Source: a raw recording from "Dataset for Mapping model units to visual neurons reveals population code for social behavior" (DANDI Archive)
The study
The authors ask how the types of lobula columnar (LC) neurons, which carry visual signals from the optic lobe to the central brain of Drosophila, together encode the sight of a female and guide male courtship. Besides courtship sessions with LC types silenced, they imaged calcium in five types (LC6, LC11, LC12, LC15, LC17).

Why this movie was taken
It is one of many recordings collected to measure LC responses to visual stimuli. A head-fixed male (4-7 days old) on an air-supported ball faced a screen on its right showing moving spots or an animated female changing size, position and rotation. The tissue is an optic glomerulus in the right hemisphere, the massed axon terminals of one LC type, not named in the file. Left: GCaMP6f fluorescence, brighter with calcium, fixed contrast. Right: smoothed rise above each pixel's 25th percentile in this clip, black to white. Single-plane two-photon imaging; 200 frames, about 0.3 s apart (15 raw frames averaged), 0-59.7 s, an excerpt from late in the session. Sideways motion was corrected; motion in depth and bleaching were not. Speckle is photon noise. Stimulus times and scale are not recorded; orientation may be rotated or mirrored.

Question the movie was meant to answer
Does calcium in these terminals change during the visual session, and if so when, where and by how much?

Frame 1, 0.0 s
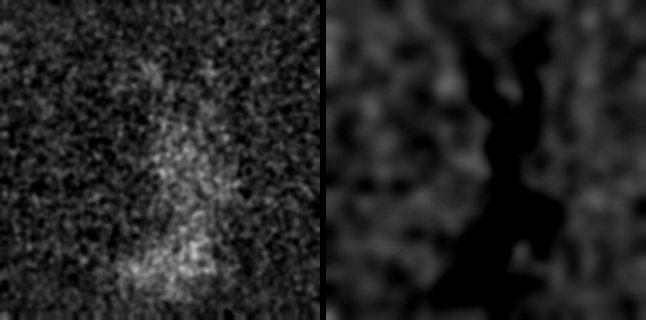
These are the output terminals of one lobula columnar (LC) cell type. Each LC neuron has its dendrites in a small patch of the lobula, so it samples one part of visual space, and sends an axon into the central brain, where axons of the same type converge in an optic glomerulus. There, spikes or graded depolarization open voltage-gated calcium channels, and calcium triggers transmitter release onto downstream neurons that can shape a male's pursuit and song. GCaMP6f follows that calcium with a lag of a fraction of a second, so it reports presynaptic drive rather than single spikes. For most LC types, labelling of single cells shows no detectable retinotopy inside the glomerulus (PMC5293491), so a moving spot or a changing female would probably excite terminals across much of the neuropil; the recording tests when and how strongly they respond.

At the start the terminals are dim. GCaMP6f fluorescence only faintly outlines an elongated glomerulus, broader at one end, with two faint strands at the other that may be entering axons. Nearly all of it sits below its own 25th percentile, but unevenly: the tip of the broad end is about a third below and the strands more than a third, while the opposite corner is nearly at that level. Low calcium would dim the terminals, either because no effective stimulus is present or because they are between responses. Because the loss is uneven and the strands nearly disappear, the imaging plane may also miss part of the glomerulus, so this is not yet a clean resting level.

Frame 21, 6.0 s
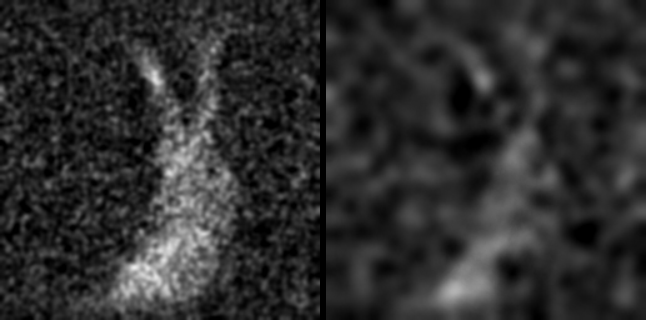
The imaging plane has probably jumped to another depth of the glomerulus, so this brightening is weak evidence that the terminals were driven. The first five seconds are not steady. GCaMP6f across the whole neuropil rises by about two thirds between 2.7 and 4.5 s, falls back by 5.4 s, and both strands fade in and out with it. Some calcium entry is possible in that swell, but axon strands that nearly vanish and return together with the neuropil fit a brain rocking slowly through the plane better.

Between 5.7 and 6.0 s the broad end changes from blunt to tapered within one 0.3 s step, both strands sharpen, and the tip brightens by about half. The middle rises less and the opposite corner of the broad end hardly at all. Visual input that depolarized many LC neurons together could brighten strands and terminals at once, and uneven drive or uneven calcium channels could favour the tip. However, calcium entry would not reshape the glomerulus this fast. Whether the outline returns as the signal decays will help separate the two.

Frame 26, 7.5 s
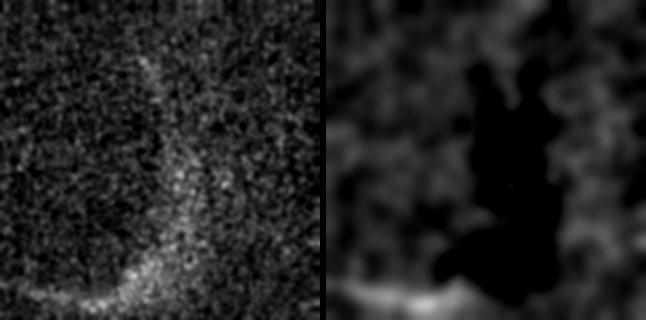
The brain has most likely moved in depth, so the plane now cuts a different part of the glomerulus, and this fall cannot be read as terminals shutting off. From 6.0 to 7.2 s GCaMP6f stayed raised, most consistently at the broad tip, while patches elsewhere flickered. Then, within about 0.3 s, almost the whole neuropil and both strands dropped below their own 25th percentile. GCaMP6f can decay fast, but calcium clearance alone should return terminals toward rest with their outline intact. Instead one strand nearly vanishes, the glomerulus narrows, and a thin process appears beyond the broad tip where little was visible before. That process is probably neurite newly in focus, not newly active. The male may have struggled or shifted posture, pulling on the brain, though his behaviour is not shown.

The raised tip kept its tapered outline until the moment it was interrupted, so no decay was seen. This agrees with plane position explaining most of that rise, though some drive cannot be excluded.

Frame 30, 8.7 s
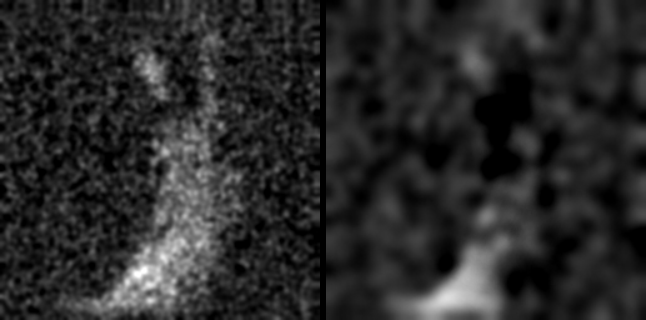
The brain is still moving through the imaging plane, and the glomerulus leaves focus and then largely returns. At 7.8 s nearly all the neuropil and both strands fade into the background, while the thin process beyond the broad tip remains. Resting terminals still hold dimly fluorescent GCaMP6f, so calcium clearance could not erase them. The outline partly returns within 0.3 s, dips again at 8.4 s, then fills in by 8.7 s with both strands visible as the process fades. This back-and-forth strengthens the depth-motion reading and suggests the process lies at a different depth from most of the terminals. Repeated body or gut movements could cause it, though neither is shown.

By 8.7 s the broad tip is well above its baseline, but the middle is only slightly raised and part of the narrow end remains below. Calcium may be high in the tip's terminals, but the plane has probably not fully returned, so bright neuropil may simply occupy formerly dim positions. No visual response can be assigned here.

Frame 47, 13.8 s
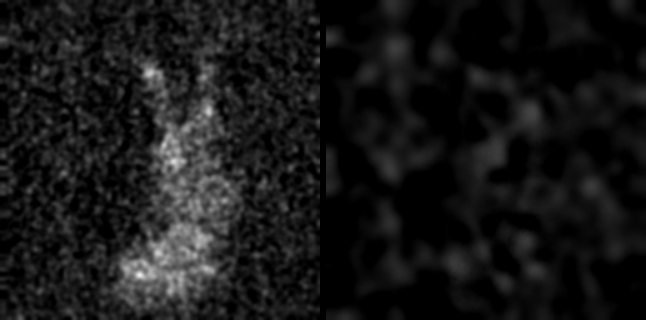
The glomerulus has held fairly steady for about four seconds and has now dropped back to baseline, but the drop again comes with a change of shape, so it probably reflects tissue movement more than terminals switching off. From 9.6 to 12.9 s both entering strands stay in view and join the neuropil, and GCaMP6f stays raised mainly in the tapered broad tip, with weaker, flickering increases in the middle and strands. By 13.8 s the taper is gone, the broad end is blunt, and almost no rise remains anywhere, although the terminals are still clearly fluorescent.

A tip-limited rise that lasts only as long as the tapered outline is what a displaced plane would produce. The extended tip at 6.0 s fits this too. A modest calcium increase, ending as the brain moved, remains possible. Brightening with an unchanged outline would be better evidence of a response.

At 9.3 s the background falls by about half, evenly across the whole field. A change this uniform is more likely a change in stray light, perhaps from the display, than a change in tissue. The terminals show no response to it.

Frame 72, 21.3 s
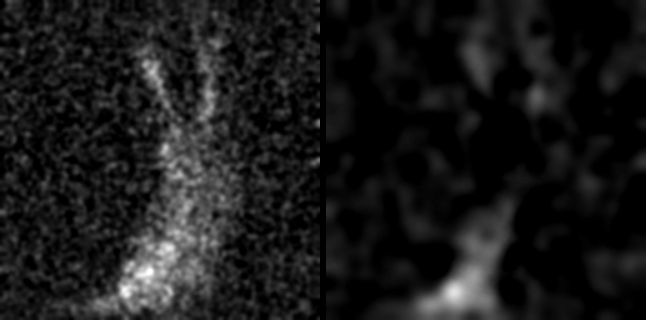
The terminals rest for about five seconds, and then another depth movement interrupts the view. From 13.8 to 18.9 s the glomerulus keeps its blunt broad end while GCaMP6f stays near baseline, with only scattered flicker. With the plane this stable, the lack of a sustained rise means these terminals received no drive strong enough to detect here.

By 20.1 s almost all the neuropil and both strands have vanished, leaving a bright, curved process beyond the broad tip. By 21.3 s the neuropil and strands are back, but the tip is tapered and bright and runs into that process, while the middle shows no rise. The plane has probably stopped at an intermediate depth, so the bright tip is more likely densely labelled neurites in focus than a local calcium response, though some added calcium is possible.

This continuity suggests the process is a neurite bundle joining the glomerulus, possibly the LC axons themselves, so my identification of the narrow-end strands as the entering axons is less secure.

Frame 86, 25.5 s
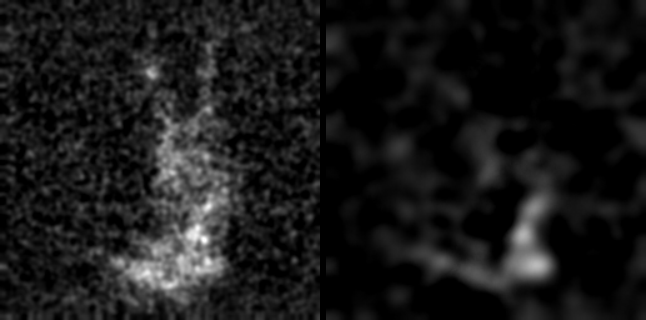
The brain probably settles slowly back towards its resting depth and is then displaced again, now exposing a different part of the glomerulus. From 21.3 to 24.9 s the tip's GCaMP6f rise weakens unevenly as the taper and the adjoining process recede. By 24.9 s the blunt broad end is back and the terminals are near baseline. GCaMP6f usually decays faster than this after calcium entry stops, so mechanical relaxation fits better, although waning drive could contribute.

By 25.5 s signal has risen along the flank opposite the earlier bright tip and in a thin band along the glomerulus's blunt end. A local calcium increase in some terminals is possible, but the broad end has also become foot-shaped, its interior has dimmed, and one strand has shrunk mostly to a spot. These changes favour a shift in depth or tilt, perhaps in a different direction from before. Rises that change place with the outline are weak evidence for a visual response.

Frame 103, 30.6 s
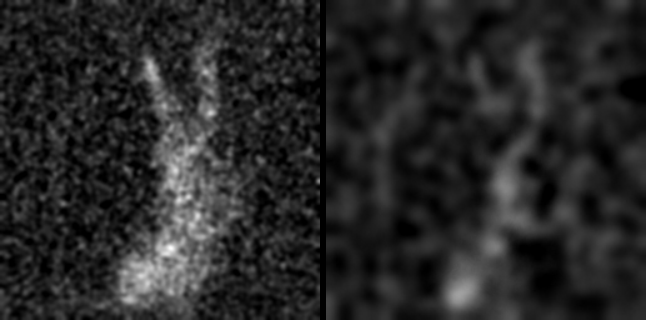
The brain returns towards its resting depth within a second, revisits the foot-shaped position, and is then jolted the other way, while the terminals show no clear calcium response. By 26.4 s the foot shape and most of the flank rise are gone, and GCaMP6f stays near baseline through 27.3 s. At 27.9 to 28.8 s the foot-shaped end returns more weakly, with a rise along the same flank and blunt rim. Repeated visual drive to one group of terminals could do this, but the pairing of pattern and outline suggests that the brain revisits a similar position.

Near baseline again at 29.7 s, the glomerulus loses about a third of its signal by 30.0 s, and the process beyond the tip reappears. This is a shallower version of the losses at 7.8 and 20.1 s, so the neuropil is leaving focus rather than being inhibited. By 30.6 s it is back, tapered, with both strands sharp. Its overall GCaMP6f is no higher than in earlier quiet tapered periods, so the bright line from a strand through the middle to the tip needs no extra calcium. Surrounding tissue brightens evenly across the field, which stray light explains better than LC activity.

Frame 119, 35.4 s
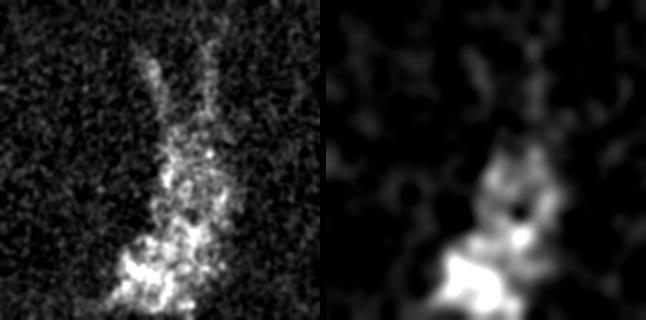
The terminals now give the most convincing calcium response so far, probably because a visual input has strongly depolarized many of these LC neurons. A weaker swell comes first: from 31.2 to 33.0 s the whole glomerulus sits about 10% above its quiet tapered level, then settles. At 34.8 s the middle and both strands brighten within one 0.3 s step, by roughly a third to a half. By 35.4 s the strands are back near their quiet level while the broad end peaks, half or more above it. The middle stays high throughout.

The whole glomerulus is about 40% brighter than in any earlier quiet view with the same outline, so movement between the depths seen so far cannot account for the rise. The order suggests axons first and terminals longer: shafts may clear calcium quickly while boutons, where calcium channels concentrate, keep gaining it. A small change of focus could contribute to that order. At the peak the neuropil breaks into bright clumps around dim gaps, which fits active boutons among unlabelled or less active processes.

Stray light across the field had just sunk to its lowest level so far. If that light comes from the display, a stimulus was probably changing.

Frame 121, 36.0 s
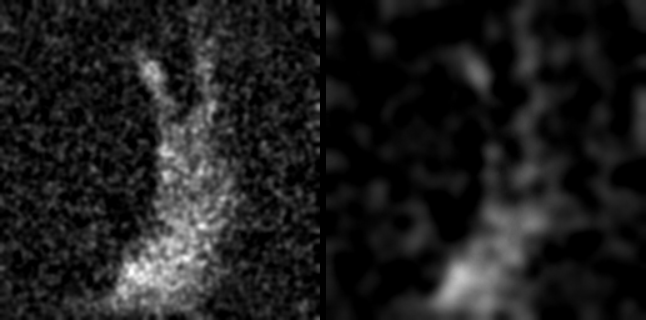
The terminals are clearing calcium after a brief burst of drive: GCaMP6f across the glomerulus loses about half its rise in 0.3 to 0.4 s and most of it by 36.0 s. At 35.7 s the broad end has lost much of its rise, yet the outline, both strands and the dim gap in the middle are still in place. The plane is therefore similar, and a fall of this speed is plausible for GCaMP6f once calcium channels close and pumps and buffers remove calcium. In other work LC-type neurons give single-peaked calcium responses lasting several hundred milliseconds (PMC9651947), much like this one. This strengthens the case for a real response, probably visual.

Many of the bright clumps stay in the same places as they fade, which supports real structure such as boutons, though some blurring by motion is possible. By 36.0 s the broad end tapers and one strand has contracted towards a spot, so a depth shift has probably joined the decay. The tip's remaining brightness is now close to what the tapered position alone shows.

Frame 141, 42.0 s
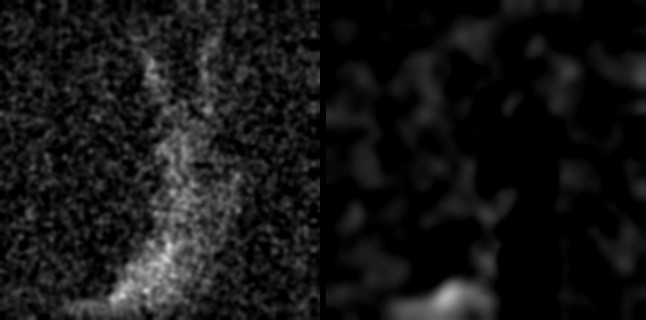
The first burst has ended, and after a quiet interval the terminals probably receive another brief one before the brain moves in depth again. From 36.3 to 39.0 s GCaMP6f stays close to the level of the quiet tapered position, with weak patches near the broad tip. At 39.3 to 40.2 s surrounding tissue brightens evenly across the field, probably from stray light, so the faintest increases then cannot be assigned to LC terminals.

At 40.5 s the broad end, both its corner and its tip, and the middle brighten together by about a quarter, while the strands do not. The outline stays blunt, the bright clumps partly match those at 35.4 s, and the rise is mostly gone by 41.1 s. A brief calcium response, smaller than the one at 35.4 s, explains this better than a change of depth. The even background drops again within about 0.3 s of the peak, so a display change may accompany it.

The taper then returns. By 42.0 s the middle, one side of the broad end and most of both strands fall below their 25th percentile, while the tip and the process beyond it hold the only rise. This resembles a partial version of the 20.1 s displacement, so the loss probably reflects neuropil leaving focus rather than inhibition of the terminals.

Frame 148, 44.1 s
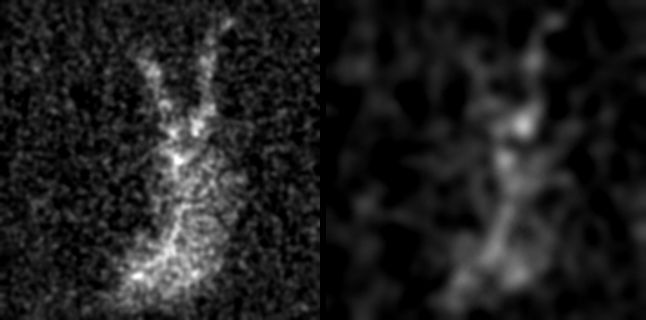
The imaging plane has probably moved to a depth that cuts along a bundle of LC axons or their main branches inside the glomerulus. Until 43.5 s the brain hovers near its tapered position: the GCaMP6f rise stays mostly at the broad tip, while the middle and strands flicker in and out. At 43.8 s the rise extends along one side of the middle. By 44.1 s the tip is blunter, the process beyond it has faded, and a narrow, beaded line runs from where the strands meet, through the neuropil, to the broad end.

Calcium entering a few strongly driven axons could also brighten such a line, and the modest rise in the surrounding neuropil leaves room for some activity. But its sudden sharpness, together with the changed outline, favours focus. This continuity makes the narrow-end strands more plausible as the LC axons than I allowed at 21.3 s, although their direction of travel is not shown.

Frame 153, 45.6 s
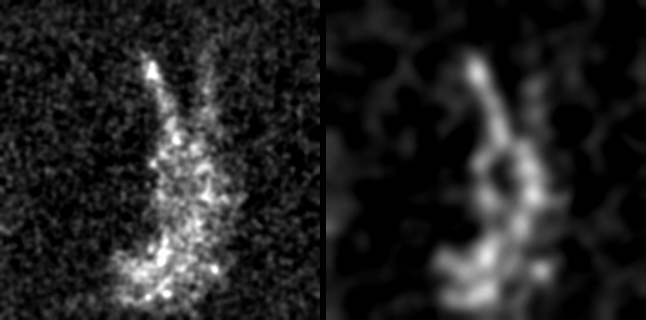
The terminals are probably receiving another burst of drive, while the brain also shifts in depth. The beaded line is mostly lost by 44.4 s, as expected for axons passing briefly through focus. Through 45.0 s GCaMP6f climbs along one flank into a tapered tip, repeating the earlier displaced state.

By 45.3 s the taper gives way to a blunter, foot-shaped end and a moderate rise spreads through the middle. By 45.6 s this has condensed into bright clumps along both flanks and the broad end, around a dim centre. One strand has brightened by nearly half while the other stays near its quiet level.

A new plane could change the outline and pattern, and the clumps here lie in different places from those at 35.4 s, so a different layer of boutons is probably in focus. But the whole glomerulus is now some 35 to 40% brighter than its quiet level. None of the depths it passed through in the first half-minute came near that. Focus alone is therefore a poor explanation for the size of the rise, and calcium entering many terminals probably supplies much of it.

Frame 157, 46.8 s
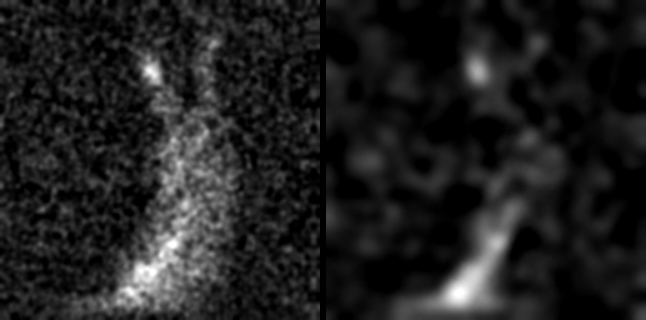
The terminals probably stay driven for about a second, with calcium rising and falling within it, before signal fades and the plane shifts. Within 0.3 s of 45.6 s, GCaMP6f drops in the clumps, the brighter strand and part of the broad end, while the foot-shaped outline stays similar. A fall without an obvious change of shape supports some real calcium entry. Many clumps keep their places from 45.6 to 46.5 s, so the same structures, probably boutons, remain in focus while their brightness changes.

The broad end brightens again at 46.2 to 46.5 s, most strongly in an oblique band, while the whole glomerulus remains about a quarter above its quiet level. Renewed drive to some terminals fits this. By 46.8 s the foot has become a taper, the process beyond the tip is faintly back, and the middle is near baseline. The band persists through this change and now runs into the tip, so it probably contains densely labelled neurites in focus, with added calcium possible.

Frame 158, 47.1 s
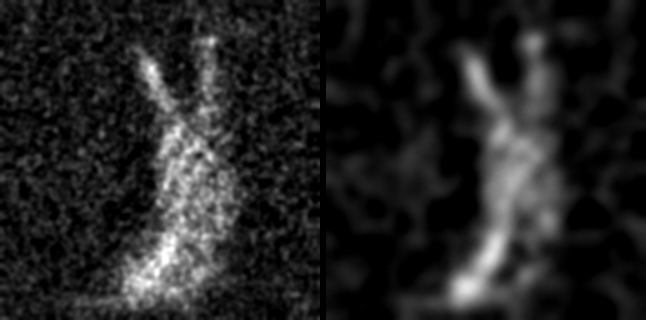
The axons and terminals are probably driven again, and a shift in depth helps bring their path into view. Within 0.3 s, GCaMP6f rises by more than a third through the middle, by about a fifth in one strand and by more than half in the other, and joins the oblique band that was already bright. The corner of the broad end rises modestly and the tip not at all. One strand also lengthens from a spot into a sharp, continuous line, so refocusing contributes to its appearance.

The strands and middle lead while the broad end lags, as at 34.8 s, which fits calcium entering active axons and their branches. The whole glomerulus is again about 30% brighter than in earlier quiet views with this outline. The path resembles 30.6 s, but there the overall signal was no higher than at rest, so focus can draw this path without explaining its present brightness. The strand and band form a nearly continuous line, which fits a neurite bundle running through the glomerulus and supports the earlier reading of the band.

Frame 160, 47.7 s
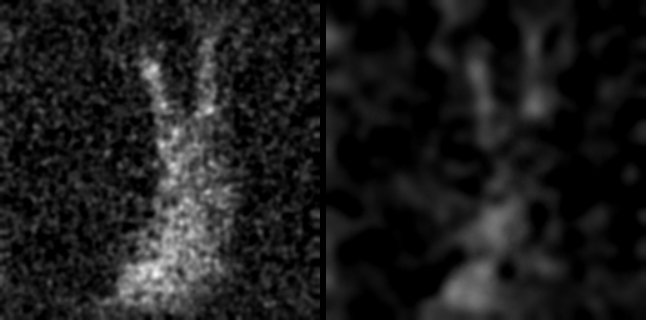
The terminals and axons are probably clearing calcium after the drive at 47.1 s. By 47.4 s GCaMP6f has fallen through the middle and weakened slightly in both strands, while the oblique band stays bright. By 47.7 s the band, the middle and the strands have all dropped close to the levels of the quiet tapered position. The whole glomerulus has lost most of its rise in 0.6 s, about as fast as after 35.4 s, and the broad outline remains tapered, so clearance is the simplest explanation.

The band lags the middle by about 0.3 s. Its neurites may have received drive slightly longer, or a small focus shift may have kept them in view. The strand-to-band path also breaks into separate pieces and the texture blurs, so some displacement, perhaps during the averaging, is likely as well. Both strands remain visible near baseline, so the plane has not left the glomerulus, and no sustained response follows.

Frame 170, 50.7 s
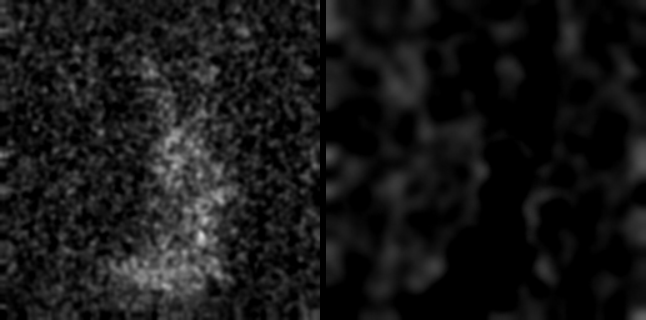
The brain probably drifts through its resting depth and out the other side over about two seconds, carrying much of the glomerulus out of focus without a clear calcium response. Through 48.6 s the outline stays tapered and GCaMP6f stays close to its quiet tapered level, with only a faint rise at the tip. By 49.2 s the broad end is blunt and GCaMP6f is near baseline. By 49.8 s the end is foot-shaped, with only small rises along one flank and where a strand joins. By 50.7 s both strands have nearly faded and most of the neuropil is below its 25th percentile.

Inhibition could lower terminal calcium, but it would not make strands fade and the outline change together. The process beyond the tip stays absent, unlike in the 20.1 s loss. The sequence from taper to blunt to foot therefore supports the guess at 25.5 s that taper and foot lie on opposite sides of the resting plane. A response now could be missed.

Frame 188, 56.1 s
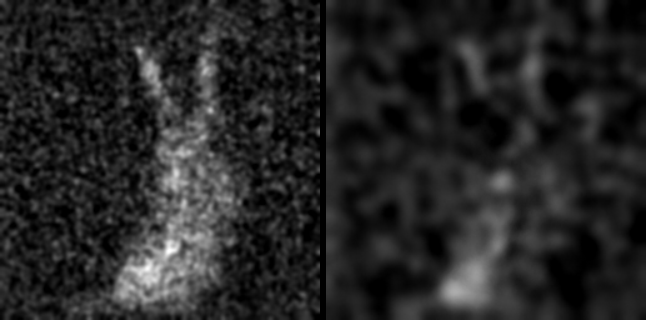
The glomerulus briefly leaves the imaging plane almost completely, for the third time, after a short, weak rise that may have been drive. By 51.6 s the neuropil and one strand are partly back in focus. At 52.5 s GCaMP6f shows a patchy rise through the middle and parts of the broad end, with both strands visible. By 53.4 s it is gone and much of the neuropil is below its 25th percentile. Calcium entering a subset of boutons could do this, but the neuropil and strands dim together afterwards, so passage through focus is at least as likely.

The broad end starts to taper at 54.9 s. At 55.5 s nearly the whole neuropil and both strands vanish within one 0.3 s step, leaving only the bright process beyond the tip. Resting terminals still hold fluorescent GCaMP6f, so a fall in calcium could not erase them; the brain has jumped in depth, as at 7.8 and 20.1 s. The glomerulus is partly back at 55.8 s with the process still bright. By 56.1 s it is tapered, with sharpened strands and an overall signal no higher than in earlier quiet tapered periods. The bright tip and oblique path therefore need no new calcium.

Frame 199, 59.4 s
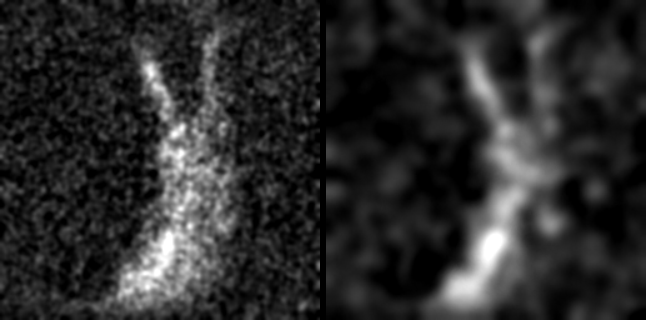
The terminals and axons are probably receiving a late burst of drive. From 56.1 to 57.6 s GCaMP6f stays near its quiet tapered level, with weak, shifting patches. At 57.9 s a strand and a thin path through the middle into the tip brighten for one step, then fade. Background falls evenly across the field at the same moment and stays low until 58.8 s, then returns. Stray light from the display would produce such a change, so a stimulus may be changing, but its nature is unknown. The dimmer surroundings are not evidence of inhibition.

From 58.8 to 59.4 s the whole glomerulus brightens by about a third. The strong rise runs from one strand through the middle into the oblique band and tip, with a smaller gain in the other strand and flank. The outline was already tapered, and the signal is about 30% above quiet views of this shape, as at 34.8 and 47.1 s when the same parts led. Calcium entering many axons and their branches explains the size best. Sharper focus on a neurite bundle probably adds to the contrast of the path, which was also visible in the quiet glomerulus at 30.6 s.

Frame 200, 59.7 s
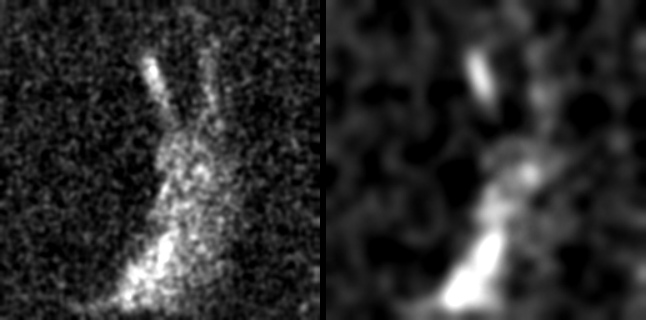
The terminals at the broad tip gain more GCaMP6f signal while the middle begins to fall, so the late burst is probably continuing as it shifts from axons towards terminals, with a small focus change added. Within 0.3 s the tip rises further, to its highest level since 35.4 s, and the oblique band stays at its peak. Meanwhile the brighter strand keeps its rise only in a short outer segment, its junction with the neuropil falls, and the rise in the middle rearranges into different patches. The whole glomerulus remains about 30% above its quiet tapered level, so the signal is being redistributed rather than lost.

Strands and middle first, broad end later, is the order seen at 34.8 to 35.4 s. Calcium clearing faster from shafts than from boutons would give this order, but it would not easily spare one sharp outer segment. A tilted strand partly leaving the plane explains that better.

The clip ends before any decay. Terminal calcium very probably changed in several bursts, but depth movement prevents an exact measure of how much. Without stimulus times its visual origin stays unproven.

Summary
Each LC neuron samples a patch of visual space and sends an axon to its glomerulus, where depolarization opens calcium channels and calcium drives transmitter release. GCaMP6f reports that calcium, but also how much labelled tissue lies in the imaging plane. Through the first 31 s the brain moved repeatedly in depth. Signal swelled and faded with the strands before 5.7 s, the outline turned tapered at 6.0 s, and nearly the whole glomerulus left focus at 7.5-8.4 and 19.5-20.4 s, partly at 30.0 s. Steady rest came at 13.8-18.9 s. Rises in this half, such as the bright tip at 21.3 s, followed the outline and added no overall brightness. The second half held several brighter episodes. At 34.8 s the strands and middle rose first; at 35.4 s the broad end peaked, then lost about half its rise in 0.3-0.4 s. Smaller or less clear bursts came at 40.5, 45.3-46.5, 47.1 and 59.1-59.7 s. Between them the glomerulus drifted out of focus at 42.0 and 50.7 s and vanished at 55.5 s.

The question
Largely yes. Calcium in the terminals very probably changed, most convincingly at 34.8-35.7 s in the middle and broad end. The strands rose briefly at its start. At 35.4 and 45.6 s the whole glomerulus was about 40% brighter than quiet views with a matching outline; at 47.1 and 59.4 s it was about 30% brighter, and at 40.5 s about 25%. No depth visited quietly in the first 31 s came close. These are estimates, because unseen depths and focus can still alter them, and only the later bursts that decayed in view can be checked for clearance; the last is cut off. Stimulus times are missing. Even dips of background light occur around some responses (34.8, 40.5, 57.9-58.8 s), and in sister recordings similar dips accompany several responses, though not all. If this is light from the display, it makes a visual origin more likely, without proving it.

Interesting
First, the brain seems to move repeatedly between similar positions, with taper and foot on opposite sides of rest, and three near-complete losses. Struggling, posture changes or gut contractions could cause this. I am fairly confident of the movement, not its cause. Volumetric imaging with a calcium-insensitive red marker, plus video of the fly, would test it.

Second, strands and middle brighten before the broad end at 34.8-35.4 s, and perhaps again at 59.4-59.7 s. Axon shafts may fill and clear calcium faster than boutons, or small focus shifts may mimic this. My confidence is low to moderate. Faster motion-corrected volumes with presynaptic labelling would separate these.

Third, a strand, an oblique band and the tip form a nearly continuous path in both quiet (30.6 s) and bright (47.1, 59.4 s) periods. It may be an axon bundle crossing the glomerulus. I am moderately confident that it is a neurite bundle, but unsure of its identity. High-resolution stacks, single-cell labelling and connectome comparison would trace it.

